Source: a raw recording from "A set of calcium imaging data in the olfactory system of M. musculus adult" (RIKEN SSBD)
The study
Two-photon GCaMP imaging of sensory neuron cell bodies, their axon terminals in glomeruli, and mitral/tufted cells in living mice. The collection compares activity during nasal airflow (natural breathing, artificial sniffing or continuous flow) and during odors at several dilutions.

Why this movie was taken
It is one trial of an odor series, acetophenone 1:100 (inferred from the file label), in a tracheotomized mouse with artificial sniffing, one cycle per 0.6 s (inferred). GCaMP3 reports calcium in mitral/tufted cells, probably dendrites in glomeruli (inferred). Both panels show the same 477 x 24 µm strip. Top: fluorescence in gray. Bottom: dF/F against the mean of 48-53 s; black no change, red to yellow to white increase, blue to cyan decrease. Frames are 0.104 s apart, each the mean of 3 scans, covering 48.0-75.8 s of an 81 s recording. Exposure lasts 12 s; onset at about 55 s is only inferred from other trials of the series. No breathing trace, and no motion or bleaching correction, so tissue movement can mimic signal.

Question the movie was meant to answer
Does mitral/tufted calcium change around the odor exposure, where along the strip, in which direction, and does any change follow the sniff cycle?

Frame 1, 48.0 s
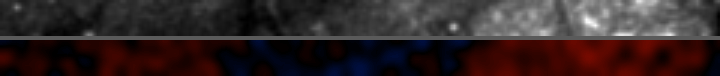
The mitral and tufted cells are the olfactory bulb's output neurons, and this strip probably crosses their apical dendritic tufts in several glomeruli. Each glomerulus collects axons from sensory neurons that carry one type of odorant receptor. Those axons release glutamate onto the tufts, while periglomerular and granule interneurons inhibit the output cells, so an odor can raise or lower their firing. GCaMP3 reports the calcium that enters as they depolarise and spike. From other work, airflow alone can drive sensory neurons, partly through their mechanosensitivity, so mitral/tufted activity often follows the sniff before any odor arrives. Here the pump probably draws air every 0.6 s, and acetophenone will test whether odor adds to, suppresses or retimes that rhythm.

The tissue is now in its pre-odor state. Resting fluorescence is strongest in one finely textured territory, split by a thin dark gap, probably two neighbouring glomeruli; this could reflect more indicator or neuropil as well as higher resting calcium. That territory sits modestly above its baseline mean, as does a dimmer stretch toward the opposite end, while the tissue between them is at or slightly below it. This may be one phase of sniff-driven activity, but a single frame cannot separate that from slow drift or tissue movement.

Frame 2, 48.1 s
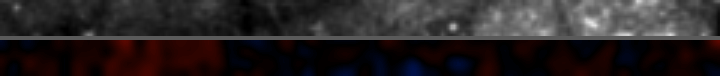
The output neurons' dendrites are still in their pre-odor state, and no clear calcium event can be claimed yet. The brightest, probably glomerular territory has lost its modest elevation and now sits near its baseline mean. The dim stretch toward the opposite end stays slightly raised, and the tissue between them has moved from slightly below baseline to patchily around it.

The bright territory's fall of about 7% of baseline within 0.1 s argues against slow drift as the cause of its earlier elevation. It is brisk but not too fast for calcium leaving GCaMP3, whose fluorescence decays in about 0.2 s in beating heart cells (PMC4630588), so dendrites falling quiet between sniffs could produce it. A small shift in focus, perhaps from pulsation, or measurement noise remains possible from two frames. The bright puncta hold their places, so large sideways movement is unlikely. A sniff-driven rhythm would need the elevation to return about every 0.6 s.

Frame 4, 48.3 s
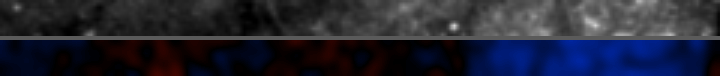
Calcium in the dendrites of the brightest, probably glomerular territory is probably falling toward the trough of an airflow-driven cycle. This territory has gone from about 8% above its baseline mean at 48.0 s to about 10% below it now, with most of the fall by 48.2 s and a little more since. A steady fall over about 0.3 s makes noise an unlikely cause.

Both sides of the dark gap fall together, and the drop ends near the territory's border, as expected if its output neurons share sensory drive that fades between sniffs. Calcium is then pumped out and GCaMP3 releases it. The baseline averages over peaks and troughs, so dipping below it does not require active inhibition. Elsewhere the tissue stays patchy, and the dim stretch has lost much of its elevation. The puncta barely shift sideways, but a change in depth remains possible. A sniff rhythm predicts recovery by about 48.6 s.

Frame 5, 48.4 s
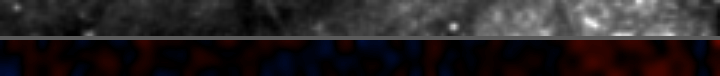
Calcium in the output neurons' dendrites is probably climbing again, as expected if a new sniff has re-excited the sensory axons feeding them. The brightest territory has jumped from clearly below its baseline mean to about baseline on one side of the dark gap and slightly above it on the other, while the rest of the strip stays patchy. This rebound meets the prediction of recovery by 48.6 s. A fall over about 0.3 s followed by a rise within 0.1 s also suits calcium entering in a burst of spikes and clearing more slowly, and GCaMP3 can follow it: its rise takes about 0.06 s in beating heart cells (PMC4630588).

The unequal recovery would fit two glomeruli with different receptors and sniff-driven input, but one frame could exaggerate that difference. The puncta hold their places, yet the dark gap brightens too, so out-of-focus light or a shift in depth may contribute. Repeated cycles at 0.6 s are still needed to establish a sniff rhythm.

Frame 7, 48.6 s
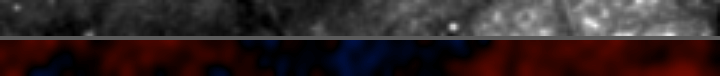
Calcium in the dendrites of the brightest, probably glomerular territory has peaked and begun to fall. Both sides of the dark gap rose clearly above their baseline mean at 48.5 s and are now only modestly above it. If a sniff drove this rise, the sensory axons' glutamate release is already waning. The whole territory has joined in, with the side nearer the middle catching up within one frame, so the two sides differ at most slightly in timing; two glomeruli with slightly different sniff-driven input remain possible.

The wider pattern from 48.0 s has returned, with the far dim stretch also raised and the tissue between at or below baseline. A recurrence after 0.5-0.6 s supports a cycle near the pump's period. The middle could be inhibited by interneurons or simply out of phase. However, the gap brightens too, and a tracheotomized mouse's own breaths, independent of nasal airflow, could shift the focus at a similar rate. A sniff-locked cycle predicts another peak near 49.1 s.

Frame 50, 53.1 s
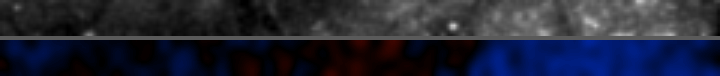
The output neurons' dendrites are still cycling in their pre-odor state. In the brightest, probably glomerular territory, calcium goes from a trough at 52.5 s to a peak at 52.7-52.8 s and back below baseline by 53.0-53.1 s, about 0.6 s per cycle and roughly 10% either side of the mean. The same rhythm more than 4 s on, with similar peaks and troughs, supports sniff-locked sensory drive, with no sign yet of adaptation or sustained inhibition.

The far side of the dark gap, away from the middle, recovers first, at 52.6 s, as it did at 48.4 s. Averaged over the pre-odor cycles it leads by about 0.03 s, which favors two glomeruli with differently timed input. The dim end follows the same rhythm only weakly, by about 2%, while the middle runs faintly opposite.

The bright territory's fine texture is slightly crisper at peaks than at troughs, so a rhythmic shift in depth could contribute. It is unlikely to cause most of the swing, because the middle's texture keeps the same contrast from peak to trough.

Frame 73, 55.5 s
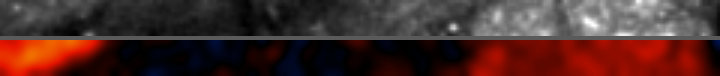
Acetophenone has probably just reached the nose, and the output neurons are responding in two separate territories. Calcium in dendrites at the dim end jumps from slightly raised at 55.4 s to the largest rise so far at 55.5 s, stopping at a sharp oblique border, probably a glomerulus's edge. Acetophenone presumably activates that glomerulus's receptor, so its sensory axons release a strong burst of glutamate. Low resting fluorescence inflates its fractional change.

The brightest territory peaks modestly at 55.1-55.2 s, falls below baseline by 55.4 s, then leaps well above that peak. This rise comes when the next cycle's should, suggesting odor added to airflow drive on one sniff, though odor could also have shifted its timing.

The middle stays patchy around baseline, showing neither clear excitation nor inhibition. Puncta hold position and earlier cycles produced nothing similar at the dim end, so movement alone is unlikely. Recurrence at later sniffs would strengthen the odor interpretation.

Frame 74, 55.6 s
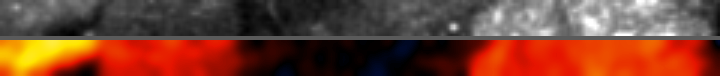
Acetophenone's drive has now recruited a third group of output-neuron dendrites, about 0.1 s after the first. The territory beside the dim end, across the dark oblique gap, goes from patchy baseline to clearly raised in one frame. It rises almost evenly and stops abruptly where the middle begins, as expected if one glomerulus's sensory axons excite its tufts together. The oblique gap separating it from the dim end stays near baseline, so calcium spreading across or scattered light from that neighbour is unlikely.

The delay probably reflects a receptor less sensitive to acetophenone, or sensory neurons the odor reaches later; local inhibition could also hold back the first spikes. Meanwhile calcium keeps climbing in the dim-end glomerulus and on both sides of the brightest territory, so the burst has not yet peaked.

This late glomerulus makes up most of the dim stretch that was faintly raised in the first frames, and it responds separately from the dim end itself. The remaining middle stays around baseline. This selectivity, with puncta in place, further weakens movement as the cause.

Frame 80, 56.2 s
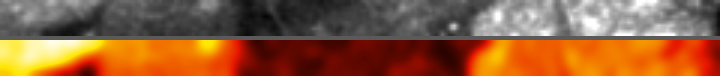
The odor-driven bursts are now riding on the sniff cycle, with different timing in each territory. Calcium in the brightest territory peaks at about 55.7-55.8 s, dips at 56.0 s and climbs again by 56.2 s. The dim-end glomerulus dips and recovers similarly. Neither nears baseline between sniffs, probably because acetophenone strengthens each burst of sensory glutamate and the next arrives before calcium clears and GCaMP3 releases it.

The late-recruited glomerulus rises until 55.8-55.9 s, then falls through 56.2 s while its neighbours rise. That supports a delayed response, from slower sensory drive or local inhibition. A compact spot near its far border stays higher as the rest declines, possibly an external tufted cell body or a dendrite bundle.

The remaining middle tissue has also risen weakly, to about 10-13% above baseline, peaking at 56.0 s as the brightest territory dips. Before odor it swung by only about 1%, so this is probably weak, late excitation there, though out-of-focus light may add to it. No suppression is evident.

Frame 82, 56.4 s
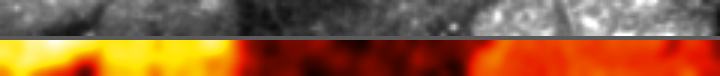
The late-recruited glomerulus is now firing its second odor burst while the brightest territory's burst wanes, so acetophenone's drive keeps a different phase in each. Dendritic calcium in the late glomerulus reverses its fall, rising modestly by 56.3 s and steeply across nearly its whole width by 56.4 s. That is about 0.6 s after its first rise peaked, as sniff-locking predicts, and the repeated lag makes a chance delay less likely. Slower sensory input or early inhibition remain candidates.

The spot near its far border, already high, now merges with the rising dendrites. It probably belongs to the same glomerular circuit but kept more calcium between bursts.

Both sides of the brightest territory hold until about 56.3 s, then drop together, still well above baseline, as sensory glutamate release presumably fades. The dim end stays near its peak, easing slightly. These opposite changes, with texture steady, make a shared depth shift an unlikely cause. The remaining middle only flickers, weakly raised, without clear suppression.

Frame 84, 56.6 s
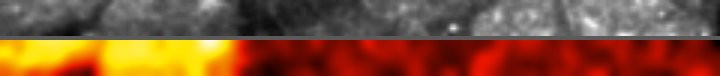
Calcium is clearing from the brightest territory's dendrites while the late glomerulus holds its second burst. The bright territory drops on both sides of the dark gap, mostly by 56.5 s, and by 56.6 s is only modestly above baseline, so my statement that it stays far from baseline between sniffs no longer holds. Its sensory drive has presumably waned with the sniff; adaptation or growing inhibition could deepen the trough, but one cycle cannot show that.

The late glomerulus stays near its peak and the compact spot climbs further, perhaps because the cell or dendrite bundle there fires longer. The dim end falls in step with the bright territory but loses only about a third of its elevation, where the bright territory loses about two-thirds, probably because its drive is stronger.

The remaining middle rises again to about 15%, some 0.6 s after its 56.0 s peak. Such a repeat, far larger than its pre-odor swing, favors weak excitation late in the sniff; a thin process there also sharpens, so a small depth shift may add to it.

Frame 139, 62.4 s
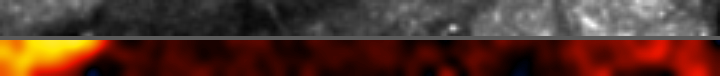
Acetophenone's strongest effect has narrowed to the dim-end glomerulus, whose sniff peaks have eased from about 115% to 70% above baseline, while the late glomerulus has fallen from bursts of about 80% to a weak cycle of 5-15% and its compact spot no longer stands out. The dim end still dips at about 62.0 s and recovers by 62.2-62.3 s without nearing baseline, so odor is probably still present and each sniff renews sensory glutamate release there. The late glomerulus has therefore probably lost most of its drive through receptor-neuron adaptation, presynaptic inhibition of their axons, or interneuron inhibition of the tufts. A weakly activated receptor would also drop out first if concentration fell.

The brightest territory's odor response has faded and its two halves have parted. The half nearer the middle cycles around baseline much as before odor, dipping just below it at 61.9 s, while the half beyond the dark gap still peaks at about 22%, twice its pre-odor size. This shows no clear lasting suppression. The tissue has begun to shift slightly, which could bias such sustained levels.

The late glomerulus and middle still rise about half a cycle away from the brightest territory. For the late glomerulus this is the timing of its stronger bursts, so these are probably their remnants. The middle's swing is nearly three times its pre-odor size, which favors weak late excitation over a depth shift of constant size.

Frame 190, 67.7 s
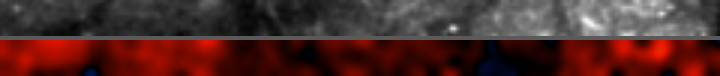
Acetophenone delivery has probably just ended, about 12 s after its inferred onset, while airflow goes on. Up to now the dim-end glomerulus has kept steady sniff peaks of about 68%; it peaks once more at 67.0-67.1 s and then loses calcium steadily to about 19% by 67.7 s, when another peak was due. The brightest territory meanwhile completes an ordinary cycle, with its trough at 67.3 s and renewed peak at 67.6 s. Without odor in that sniff, sensory axons presumably send the dim end no new glutamate burst, so calcium clears and GCaMP3 releases it.

The late glomerulus does the reverse. Its rise across its width at 67.3 s comes when its usual late-phase swing is due, but reaches about 17% where recent peaks were 9-11%, and it stays raised through 67.7 s, with its compact spot returning. The neighbouring middle's rise fades as the bright territory recovers, so a depth shift alone would not explain this. It is probably a small off-response, perhaps release from inhibition driven by the dim end. In other mice, mitral and tufted off-responses may come from released inhibition (PMC13066794). That fits inhibition during odor but does not exclude receptor adaptation, and neither the inhibition nor the odor's end is directly visible.

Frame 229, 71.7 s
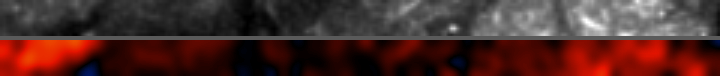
The dim-end glomerulus fell silent for only about one sniff and is again strongly active, with each sniff probably evoking glutamate release from its sensory axons. Its dendritic calcium sinks to about 5% above baseline at 68.1 s, jumps to 47% by 68.3 s, builds to about 65% at 69.5-70.2 s, and then eases to 54% at 71.3 s, with the same sharp oblique border. Odor lingering in tubing or mucus, slow receptor-neuron recovery or persistent circuit activity could each sustain this; the frames cannot separate them. In other mice, odor-specific bulb activity can outlast the odor by many seconds (PMC13066794), though that activity tends to oppose the odor response rather than repeat it.

The late glomerulus returns near baseline, so its off-response was transient. Its quiet while the dim end is active would fit inhibition between them, though nothing drops clearly below baseline there.

The brightest territory never misses a cycle, so airflow drive continued through the pause. Its peaks now reach about 29% beyond the dark gap and 16% on the nearer side, larger than before odor, so airflow may drive its output neurons harder once the odor ends. It leads the dim end by about 0.1 s. The middle's faint opposite rise keeps its timing while the tissue's own small movement slips against the cycle, so movement is unlikely to cause it.

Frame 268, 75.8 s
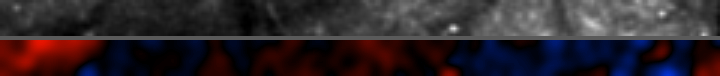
The output neurons still follow the sniff, and the dim-end glomerulus has not returned to its pre-odor state about 8 s after the inferred odor end. Its dendritic calcium reaches a trough at 75.3 s, rises together with the brightest territory at 75.4 s, and is still about 15% raised at 75.8 s, when that territory has fallen below baseline. Each sniff therefore probably still renews sensory glutamate release there on top of a shrinking sustained elevation, with peaks down from 54% to about 33%. Lingering acetophenone or persistent circuit activity remain candidates. Bleaching would lower the signal, so it cannot explain this.

The brightest territory's cycle has stayed large. Peaks are about 30% beyond the dark gap and 22% on the nearer side, compared with roughly 10% before odor, so its airflow-driven response is enhanced after the odor rather than merely restored.

The late glomerulus sits about 3% below baseline through most of the cycle. It was already slightly below just before the odor, so this is weak evidence for suppression, and slow drift in so dim a tissue would look the same.

The remaining middle still runs faintly opposite to the brightest territory. The tissue's small movement slips by more than a quarter of a cycle against that rhythm over these seconds while the two territories stay locked, so movement is unlikely to drive either.

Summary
Mitral and tufted cells receive odor- and airflow-driven glutamate from sensory axons in glomeruli, while interneurons limit their firing. The strip probably crosses their dendrites in several glomeruli.

From 48 to 55 s, the brightest territory cycled every 0.60 s by about 10%, probably following airflow. At 55.5 s, dim-end and bright-territory dendrites gained calcium together, and a late glomerulus joined at 55.6 s. Sniff-paced bursts followed, with the late glomerulus about half a cycle behind, and the middle rose weakly with a similar phase. By 62.4 s the late glomerulus was down to a weak cycle and the brightest territory's response had mostly faded, more completely on the side nearer the middle. The dim end's peaks fell from about 115% to 70% above baseline by 62 s, probably through adaptation, and then held steady.

About 12 s after onset, dim-end calcium collapsed, reaching about 5% above baseline at 68.1 s, as the late glomerulus rose slightly and transiently. The dim end restarted at 68.2-68.3 s, built up until about 70 s, then weakened but was still cycling and raised at 75.8 s. The brightest territory's airflow-like cycle continued throughout and became larger than before odor.

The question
The movie answers most of it. Calcium clearly increases around the inferred exposure: at 55.5-55.6 s in the dim end, the late glomerulus and the brightest territory, followed by a rise of about 10-15% in the middle. By 62.4 s only the dim end holds a strong response. Three repeat trials show the same order, fading, pause and restart. Convincing suppression is absent; the late glomerulus's slight dip at 75.8 s could be drift.

The changes follow a 0.60 s cycle that matches the inferred sniff period and keeps a fixed phase within each stage. The tissue's small movement slips against that cycle, notably after the odor, while the calcium rhythm does not, so movement is unlikely to be its main cause. Without a breathing or valve trace, sniff-locking and exact odor timing remain inferred. A slow shift of the tissue during the odor could bias small sustained levels.

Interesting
1. The dim end misses one sniff response as the inferred 12 s exposure ends, then restarts and stays active for at least 7 s. In all four trials the last full peak comes 11.5 s after onset and the restart peak 12.8-12.9 s after it, so the pause is tied to the odor's timing. Removing odor may briefly interrupt sensory drive or trigger inhibition before lingering odor or circuit activity restores firing. I am confident of the pause and unsure of its cause. Measuring odor with a photoionisation detector, switching a blank valve and imaging the sensory axons would separate these.

2. The late glomerulus starts 0.1 s late, fades during odor and rises slightly as the dim end falls; the rise exceeds its preceding peaks in three of four trials. This could reflect inhibition between glomeruli, although strong lateral inhibition was scarce when tested directly in mice (PMC6367436), and adaptation could explain the fading. I have good confidence in the pattern and low confidence in the mechanism. Imaging its sensory axons and silencing interneurons would test it.

3. The brightest territory's odor response fades while its airflow-like rhythm persists, and after the odor its swing is about one and a half times the pre-odor size in all four trials. Odor and airflow drive may adapt separately, or odor exposure may leave the glomerulus more responsive to airflow. I am confident of the increase and unsure of the cause. Varying airflow and odor independently, with motion-corrected imaging and a calcium-insensitive reference fluorophore, would test it.

